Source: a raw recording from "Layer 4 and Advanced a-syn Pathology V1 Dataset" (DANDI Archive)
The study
Alpha-synuclein preformed fibrils, which seed Lewy-like aggregates, were injected into mouse primary visual cortex (V1). Neuronal calcium was then imaged there in vivo, in layer 4 at 3-6 months and in another mouse line at an advanced stage of pathology. The files do not say whether this mouse got fibrils or was a control.

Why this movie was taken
It is one of many runs collected to follow V1 activity after injection. Live Scnn1a-Cre:GCaMP8s mouse 1095, 6 months after injection, two-photon imaging. GCaMP8s, mainly in layer 4 excitatory neurons, brightens when they fire; it does not label aggregates. The run is labelled DG, read as drifting gratings; stimulus times are not stored. Left: fluorescence, fixed contrast. Right: same field, rise above each pixel's 30th percentile in this clip (dF/F, black 0% to white +108%); fine speckle is noise, embossed edges are tissue motion. Raw frames 652-1251 of 1500, taken at 10 Hz, four averaged per frame: 150 frames, 0.4 s apart, 0 to 59.6 s. Brief events are blurred by averaging. Frames were rigidly aligned and smoothed; bleaching was not corrected. Spatial scale not recorded; view may be rotated or mirrored.

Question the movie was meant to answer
Which labelled cells, if any, change in calcium signal during this run, when, and how are any changes distributed across cells and time?

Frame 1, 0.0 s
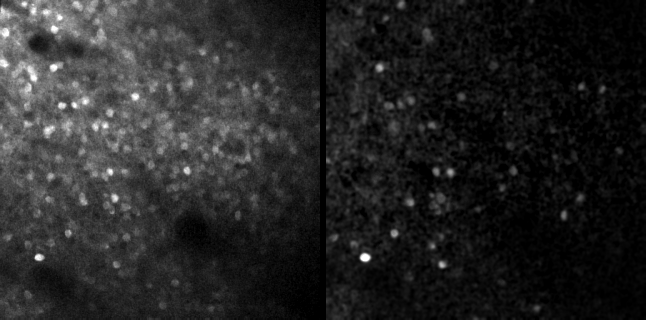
The field is a layer 4 network in mouse V1, made up mainly of excitatory neurons that receive visual input from the thalamus and pass it on, largely to layer 2/3. When one of these cells fires, calcium enters through voltage-gated channels and binds GCaMP8s, so the soma brightens and then dims as calcium is cleared. Many small labelled somata lie packed in a hazy neuropil of dendrites and axons, and the unlabelled round voids are probably blood vessels. Some somata look like rings, as expected when the sensor is kept out of the nucleus.

The run probes whether these neurons still respond, and in what pattern, six months after injection. Drifting gratings would normally recruit different orientation-preferring subsets in turn, but no stimulus times are available here, and aggregates are not labelled.

Activity is already under way but sparse. One soma is far above its own baseline, near or beyond +100%, so it has probably just fired a burst. A couple of dozen others, including a neighbouring pair, are raised more modestly, while most labelled cells sit near baseline. Several cells bright in raw fluorescence show little rise, so their brightness probably reflects sensor level or resting calcium. The dim side of the field may hide weak responses.

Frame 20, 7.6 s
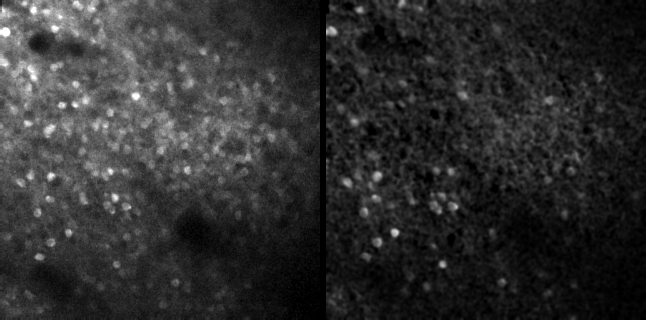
Activity passes between small groups of cells rather than engaging the layer together. The soma that was most active at the start decays from about +130% to near +15% by 2.8-3.2 s, then climbs again to about +90% at 4.4-4.8 s before settling near +40-55% until about 6.8 s. It therefore nearly cleared its calcium and fired a second bout rather than firing on at a lower rate. Two neighbouring somata farther up in the field take over in between: one is clearly raised by 1.2 s, both are strong at 2.4 s, they dip near 5.2 s, recover by 6.4 s and are nearly back to baseline at 7.6 s. One member of the pair nearer mid-field that was raised at the start also fires again, peaking near +90% at 5.6-6.0 s. From 5.2 s, another scattered group near the first soma joins in, with several cells raised by 7.6 s. Shared input, perhaps one grating, could explain this, but stimulus timing is unknown.

At 7.6 s the neuropil also brightens diffusely, most obviously away from that group. This could be synchronous axonal and dendritic activity, but the mottled dark spots suggest tissue motion contributes.

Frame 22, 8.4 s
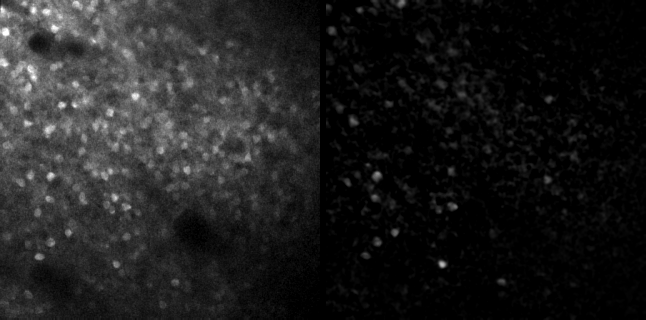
The shared activity subsides quickly, leaving a few neurons still elevated. The diffuse neuropil signal weakens by 8.0 s and has largely gone by 8.4 s, persisting only as a faint patch mid-field. GCaMP8s is fast enough for this to be a brief volley in axons and dendrites ending. However, the dark mottling fades at the same time, so tissue settling back into focus could account for part of the drop.

The somata do not all follow this decline. In the recently recruited group, the tight cluster falls until mainly one member stands out, and several scattered neighbours dim. One soma beyond the cluster instead peaks at 8.0 s and is still the strongest in the field at 8.4 s; another stays clearly raised throughout. These probably kept firing as the others slowed or stopped. Because neuropil light also leaks into somatic signals, small declines in the rest need not mean less firing.

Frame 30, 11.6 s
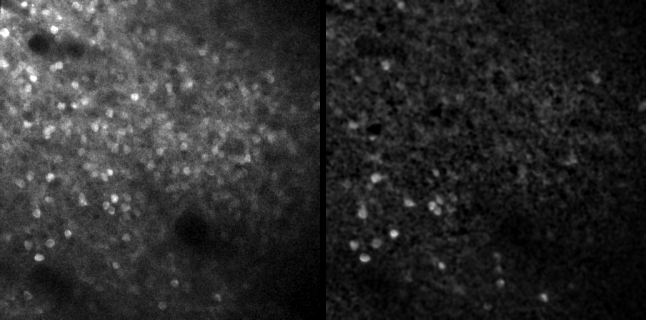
After a short lull, the network recruits a second set of cells that partly overlaps the first. By 9.6 s most of the earlier group is weak. The soma that peaked at 8.0 s fades more gradually, reaching about +20% at 10.8 s, but then rises again to about +50-60% by 11.6 s, so it probably fired a second bout rather than simply tapering off.

From 10.0 s two separate somata rise sharply and stay up, suggesting continued firing, while a neighbour of one is strong at 10.4 s but has dropped by 11.2 s. The tight cluster reactivates from 10.4 s, and by 11.6 s several of its cells are raised, though the member that led at 8.4 s is not prominent. Others nearby join late, including a soma in the dim lower part of the field whose raw fluorescence roughly doubles by 11.6 s. This partial overlap could reflect a new grating, or spontaneous or state-dependent drive.

The broad haze at 11.6 s may include neuropil activity, but a soma-sized dark spot suggests tissue movement or a focus shift, so small rises are uncertain.

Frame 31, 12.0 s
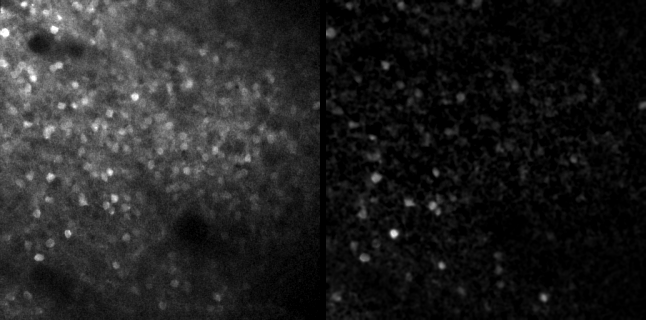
The broad signal collapses within 0.4 s, while a sparse set of neurons stays active, separating cell-specific firing from whatever lifted the whole field. The haze may be a brief neuropil volley ending, since GCaMP8s can decay quickly, or tissue returning into focus. The soma-sized dark spot no longer stands out, but its surroundings are now near zero too, so this does not settle it.

The clearest evidence of firing is one soma below the tight cluster, which brightens against the general fall and becomes the strongest in the field; it probably fired again. The strong soma above the cluster and two scattered cells farther down hold nearly steady, so they are probably still spiking. In the tight cluster, most members fade, leaving one or two raised, and several neighbours also dim. These may have slowed or stopped, though losing the shared background exaggerates their drop. A few other somata now show weakly, possibly just easier to see without haze.

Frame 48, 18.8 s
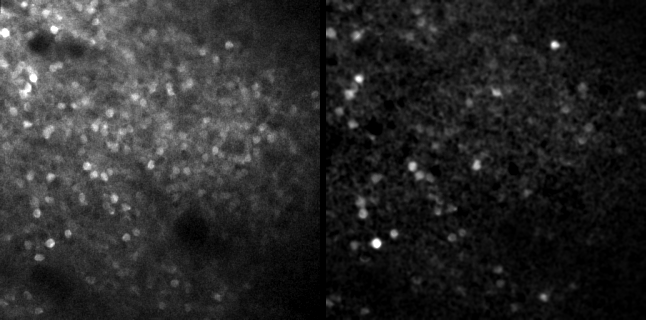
The network falls quiet and then recruits a largely new set of cells, adding to the evidence that activity moves between partly overlapping groups. By 12.8-13.2 s nearly all cells have dimmed. At 14.0-14.4 s a few of the earlier group rise again, including the soma below the tight cluster, and one soma across the field flares to about +90%, so these probably fired. Streaky texture at 14.4-15.2 s points to tissue motion and makes weaker rises unreliable.

After another lull at about 16 s, a neighbour of that soma, already raised, climbs to become the strongest cell by 17.6 s, reaching about +140% at 18.4 s. A small trio above the cluster and a separate soma beside it switch on by 17.6 s and stay up, suggesting continued firing. A distant soma and a neighbouring pair strengthen through 18.4-18.8 s, while the formerly steady soma above the cluster fades.

The field-wide lulls at about 8.8, 12.8 and 16.0 s are spaced close to four seconds apart. Such regularity is easier to explain by a repeating visual stimulus than by wandering arousal, though no stimulus times confirm it. Diffuse signal also returns, probably partly neuropil; the soma-sized dark spots within it could be quiet cells or shifted tissue.

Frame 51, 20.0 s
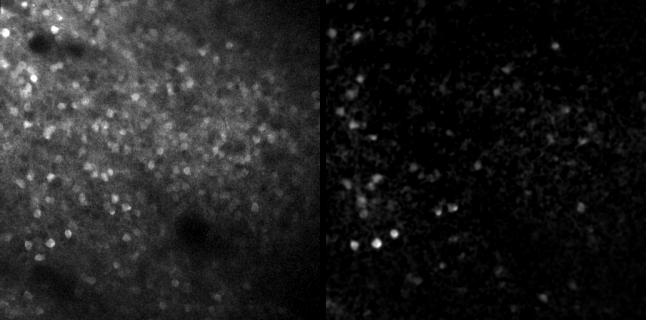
Activity hands over again, and this time the newly active cells lie close to the strongest soma. That soma is already declining, from about +140% at 18.4-18.8 s to about +100% at 20.0 s, although it still looks saturated in the rise map; so gradual a fall suggests its firing is slowing rather than ended. Meanwhile its two flanking neighbours brighten from moderate levels, clearly by 19.6 s, and are strong at 20.0 s. A nearby pair also climbs between 19.2 and 20.0 s. Because these rises run against falling diffuse signal, new spiking explains them better than shared neuropil light.

The other recent recruits fade: the trio, the soma beside it, the distant soma and the pair farther up all decline over about a second, as expected if firing slowed or stopped and calcium was being cleared. Two other somata join only briefly, raised at 19.2-19.6 s and weaker by 20.0 s.

The overlap suggests shifting shared input, perhaps a changing grating. The diffuse drop probably includes neuropil quieting, but fine streaks at 20.0 s suggest movement contributes.

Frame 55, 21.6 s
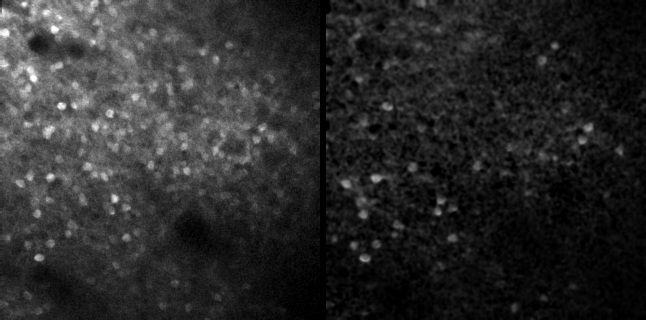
The network winds down and then, within one 0.4 s step, recruits a different set of cells. From 20.0 to 21.2 s the strongest soma and its two flanking neighbours fade gradually, and so does the nearby pair, so their firing probably tapered rather than stopping at once. The field-wide trough at 20.8 s again follows the previous one by four to five seconds.

At 21.6 s a soma just below that trio brightens sharply, as do one farther up and a well-separated pair across the field, which was only weakly raised before. Two somata near the tight cluster also strengthen again, so the new set again includes some earlier participants. The brightest signals are crescents along the same side of each cell, so a small displacement of the tissue exaggerates them. Raw light summed over a wider area around several of these cells rises too, however, which makes some new spiking likely.

A broad signal rises with them, as at 7.6 and 11.6 s. Synchronous neuropil input could produce it, with quiet somata and a vessel left as dark spots. Fresh blanking along the field edge agrees with some tissue movement, so weak rises are uncertain.

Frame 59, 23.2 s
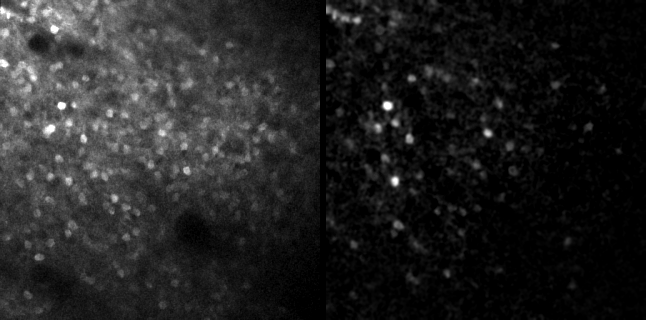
The network hands over to another sparse set, this time led by three separated somata. One, only faintly raised at 21.6 s, brightens clearly at 22.0 s, when the other two are just emerging; all three are strong by 22.4 s, the later two having more than doubled in raw fluorescence. They stay high to 23.2 s while the diffuse signal drains away around them, though the one farthest from the other two dims slightly. Such large, lasting rises against a falling background point to firing, probably sustained, in these neurons rather than shared neuropil light. Around the first, several neighbours join at +50-75%, one still strengthening at 23.2 s, whereas others peak at 22.4 s and fade.

Most cells raised at 21.6 s have dropped sharply by 22.0 s, so that recruitment was brief. The bright strip at the field corner may be shifted tissue. A grating change could drive this turnover, but its timing is unknown.

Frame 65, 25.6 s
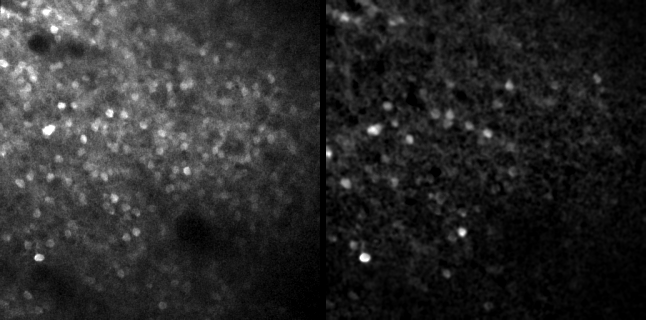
The leading group winds down at different rates while the layer reaches a lull, and then a new set of neurons takes over in steps. Of the three leaders, the lowest falls furthest, from about +100% at 23.2 s to +25-30% at 24.8-25.2 s, which suggests tapering firing. The other two, one of them the first to switch on, decline but still hold at roughly +40-60%, so they probably keep spiking. A soma above them peaks at 23.6-24.0 s and then fades too.

The surrounding signal is lowest at 24.4-24.8 s, yet one soma jumps up at 24.8 s and a close pair strengthens through 25.6 s; against so little background, new firing is the best explanation. A loose row of mid-field cells emerges at 25.2 s, and by 25.6 s two distant somata lower in the field become the strongest, brightening in raw fluorescence as well.

Diffuse signal returns at 25.6 s, and the former leaders edge up with it. Synchronous neuropil input would fit, but dark spots and a bright field edge suggest some tissue movement. The staggered onsets argue against a single shared trigger for the whole set.

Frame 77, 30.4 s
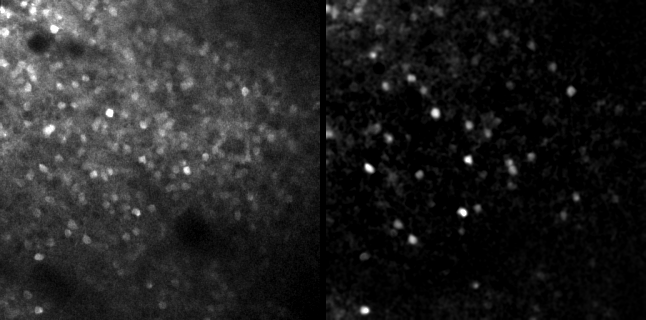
The layer enters its busiest spell so far: 29 of 167 followed somata are strongly raised at 26.4 s, almost twice any earlier count, and a second wave follows a dip at 28.0 s. The two distant somata that led at 25.6 s stay raised until 28.0 s, then fade. Meanwhile a mid-field soma above the large unlabelled void becomes one of the strongest by 26.4 s and holds to about 29.2 s before declining, consistent with some three seconds of sustained firing.

Another mid-field soma and one beside that void, just above one of the former leaders, rise at 26.0-26.4 s, dim by 28.0 s, and are strong again by 29.6 s. The one beside the void goes from about +120% to +35% and back above +110%, so both probably fired a second bout. Of a close pair that emerges at 28.4-28.8 s, one member peaks first; both exceed +100% at 29.2-29.6 s and then fall, the first further. Several others climb to 30.0-30.4 s, including one near the field edge at about +150%.

The diffuse signal persists until 29.6 s, sagging only at 28.0 s, and is nearly gone at 30.4 s. Neuropil quieting may contribute, but somata also look sharper, so refocusing probably does too. The late somatic rises against this drop favour real spiking, perhaps from a changed grating.

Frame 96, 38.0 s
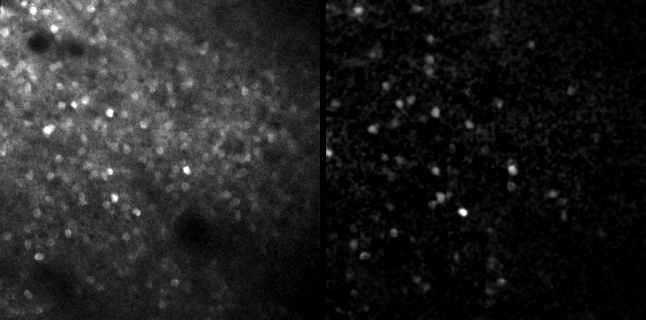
A cohort of neurons now stays on together for several seconds while others turn over around it. The soma beside the large unlabelled void is the strongest, climbing from about +140% at 30.4 s to about +200% or more at 33-37 s and still above +120% at 38.0 s. It is not alone: about ten scattered somata average +80-95% from 30.4 to 34.4 s and then decline together, to about half that by 36-37 s. GCaMP8s decays far faster, so these cells probably fire continuously or repeatedly, as a shared visual drive could make them do. Slow calcium clearance is less likely, and a slow focus shift could enlarge some rises, since inactive tissue texture also differs slightly here; nothing links this to pathology.

Elsewhere, activity moves on. The edge soma that was strong at 30.4 s falls to about +55% by 31.6 s and is near baseline by 32.4 s. Of the close pair lower in the field, the member that had faded fires again to about +150% at 31.6-32.0 s while its partner stays up; the first is near baseline by 34.4 s, while the partner tapers past 35.6 s. In a touching mid-field pair, one member leads from 32.8 to 35.6 s, then fades, leaving its partner brighter at 38.0 s. This suggests that close neighbours are driven separately, although their light may mix.

By 36.8-38.0 s, most responses are modest. A few somata farther up and a small group beside the persistent neuron emerge, the latter also in raw fluorescence.

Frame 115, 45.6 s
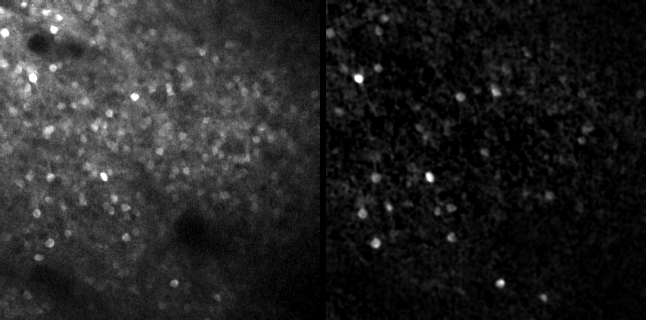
The network ends one pattern of activity, passes through a lull, and recruits another sparse set, part of which has led before. The persistently active soma near the large void dims sharply by 39.2 s and is near baseline by 41.6 s, so it does clear calcium within seconds. This weakens the slow-clearance alternative and favours sustained firing before then. A strong neighbour farther up stays raised to about 39.6 s and is gone by 41.6 s, when nearly the whole layer is quiet.

By 42.4-43.2 s one soma below the paired dark voids is strongly active, and it stays so through 45.6 s, probably by continued spiking. A second, mid-field soma jumps up at 44.0-44.4 s, while the modestly raised cell touching it fades, again suggesting that close neighbours are driven separately. Two cells farther up and one low in the field build to 45.6 s, the last having been raised before the lull. The soma that was strongest at 17.6-18.8 s is raised again from 42.0 s, with several of its partners from that time, including one in the dim lower field at about +85% by 45.6 s. Such a partial return would be expected if a similar grating reappeared, though spontaneous reactivation is possible.

Diffuse signal comes and goes (39.2, 43.2 s), from neuropil or movement, but the strongest responses persist at 44.4 s without it.

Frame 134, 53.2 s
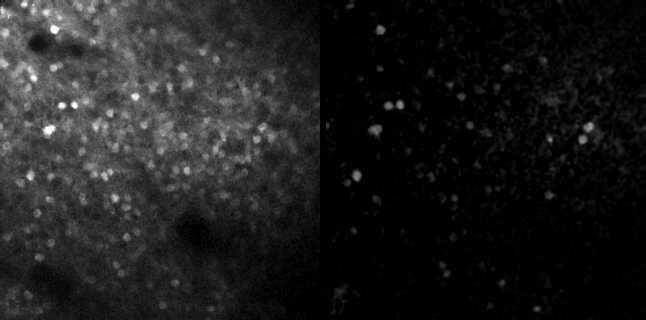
The network hands over from one sparse set to another through a brief lull, and each neuron keeps its own time course. In the old set, the mid-field soma drops to about half by 46.8 s and fades from there, so its firing probably slowed early. The soma below the paired dark voids stays strong to 48.0 s, even as the diffuse signal vanishes, then declines, so it probably kept firing for several seconds; the soma that had led at 17.6-18.8 s and one low in the field also hold until about 48.0 s.

The new group switches on in steps from the lull at 48.0-48.8 s. One soma in the lower field is at about +75% by 49.2 s, when another below the paired voids and one member of a close pair are also raised. By 50.8 s both members of that pair and a soma near the field edge, with its neighbour, flare. Diffuse signal rises with them and is gone by 52.0 s, from neuropil, movement or both, but these four cells remain active without it. By 53.2 s the leading member has dimmed to match its steadier partner, again suggesting separate drive. Meanwhile a tight doublet below them strengthens again, as does a distant pair, so recruitment continues. A changed grating or spontaneous drive could explain this.

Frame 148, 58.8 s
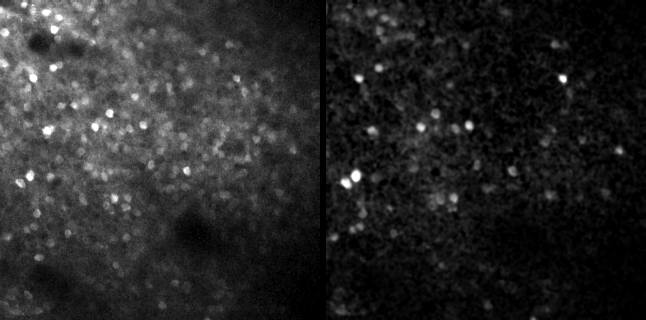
The network turns over again, then re-engages several of the same neurons, so part of one group seems to be driven twice about 4 s apart. In the close pair, one member is quiet by 55.2 s while its partner lasts to 56.0 s, and the distant pair has faded by 55.2 s. A mid-field soma switches on by 54.0 s and stays raised to 58.8 s, so it probably keeps firing. A soma farther up builds to a peak at 56.8-58.0 s, then declines as its neighbour strengthens.

The soma near the field edge, another mid-field soma and a distant one are active at 54.0-55.2 s, sag by 58.0 s and surge at 58.8 s. The edge soma's neighbour becomes strong with them and brightens in raw fluorescence too, supporting renewed spiking.

Diffuse signal returns at 58.8 s, so shared input is plausible, perhaps a grating or arousal. Neuropil light and movement may inflate the weaker rises.

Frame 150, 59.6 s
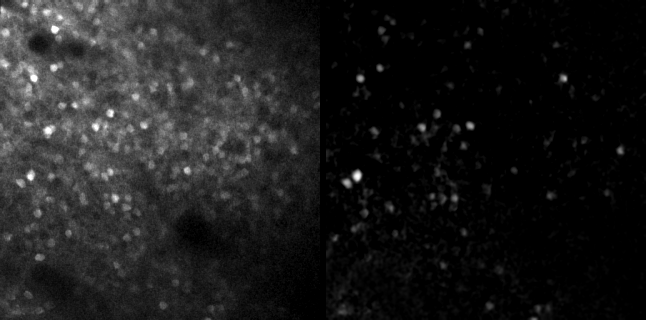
The re-engaged group begins to wind down as the movie ends, with its cells fading at different rates. The diffuse signal drops first: by 59.2 s it is largely gone from the dimmer side of the field, and by 59.6 s only faint patches remain. A neuropil volley ending could explain this, as could tissue settling back into focus.

Of the pair near the field edge, the inner soma is still the strongest cell at 59.6 s, so it probably keeps firing, while the outer one dims clearly after 59.2 s. The distant soma and several mid-field cells also fade but stay above baseline, consistent with slowing spikes and calcium clearance. Because these cells outlast the haze, their surge at 58.8 s was probably real spiking, with shared light inflating its size.

Across the minute, many neurons respond, in sparse, changing and partly overlapping sets, and the field as a whole waxes and wanes about every 4 s. That rhythm is clear in another visual-stimulation run of this mouse but not in its spontaneous run, so a repeating stimulus probably paces it. Which grating drove which cells still cannot be read without stimulus times, and nothing here assigns the turnover to pathology.

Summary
Layer 4 excitatory neurons in V1 take up visual drive from the thalamus. When they fire, calcium enters and GCaMP8s brightens, then dims as calcium is cleared. Throughout this minute the network worked through sparse, changing and partly overlapping sets of cells, while most labelled neurons stayed near baseline at any moment. The whole field also waxed and waned about every 4 s, with lulls near 8.8, 12.8, 16, 20.8, 24.4, 32.4, 36.4, 41.2, 44.4, 48 and 52.4 s. One soma led at 0 s and fired again at 4.8 s, and a second set formed by 10-12 s. Largely new cells led at 17.6-20.0 s, and three separated somata at 22.4-23.2 s. The busiest moment came at 26.4 s, and from about 29 to 35 s some ten scattered neurons stayed raised together, the strongest beside the large unlabelled void. By 41.6 s the layer was almost quiet. The set active from 42 to 48 s included several leaders of 17-20 s; another set followed from 49-51 s, and several cells active at 54-55 s surged again at 58.8 s. The strongest somatic responses often outlasted the diffuse signal, which supports real spiking.

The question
The movie answers this partly. Many neurons clearly change: about 150 followed somata exceed +40% at some time, in sparse groups scattered across the visible layer, with occasional close pairs or clusters. Different cells dominate at 0, 12.0, 23.2, 38.0 and 59.6 s, showing the turnover directly. Individual responses last from under a second to about twelve seconds, and many cells fire more than one bout. The 4 s rhythm appears in this mouse's other visual-stimulation run and in another mouse's, but not in this mouse's spontaneous run, so much of the activity is probably stimulus-paced. Weak rises during diffuse episodes (7.6, 11.6, 21.6, 58.8 s) are uncertain, and the dim side of the field may hide responses. Without stimulus times, the movie cannot show grating tuning, and without treatment identity it cannot show an effect of pathology.

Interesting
1. A cohort stayed on together around 29-35 s; its strongest member stayed above +40% for about 11 s before clearing its calcium. The largely steady vessel outlines argue against a large focus change, but a small one is possible. Sustained firing under shared drive seems likely, with moderate confidence. Separately, part of the 17-20 s set returned at 42-48 s, more similar than any other widely separated pair of epochs, as a repeated or similar grating would produce; one return is weak evidence. Stimulus-aligned repeats would test both, and targeted electrophysiology would test intrinsic hyperexcitability.

2. Touching neighbours often differed in timing (32.8-38.0, 44.4, 53.2 s), and close pairs were on average no more alike than distant ones. This fits the mixed tuning known in mouse V1, although other work finds weak local clustering [PMC4974656]. I am fairly sure of the timing differences, less sure of the cause. Tuning curves for adjacent cells would test it.

3. Diffuse signal rose repeatedly and could fall within 0.4 s (11.6-12.0 s). Its 4 s component is nearly the same fraction of brightness everywhere, so stray screen light is unlikely, and it does not track residual sideways movement. Coherent neuropil responses to gratings are known in mouse V1 [PMC5519560] and are the favoured cause, with moderate confidence; axial movement, blood-volume or field-wide gain changes remain possible. Stimulus and running records, with a calcium-independent reference fluorophore, would separate them.

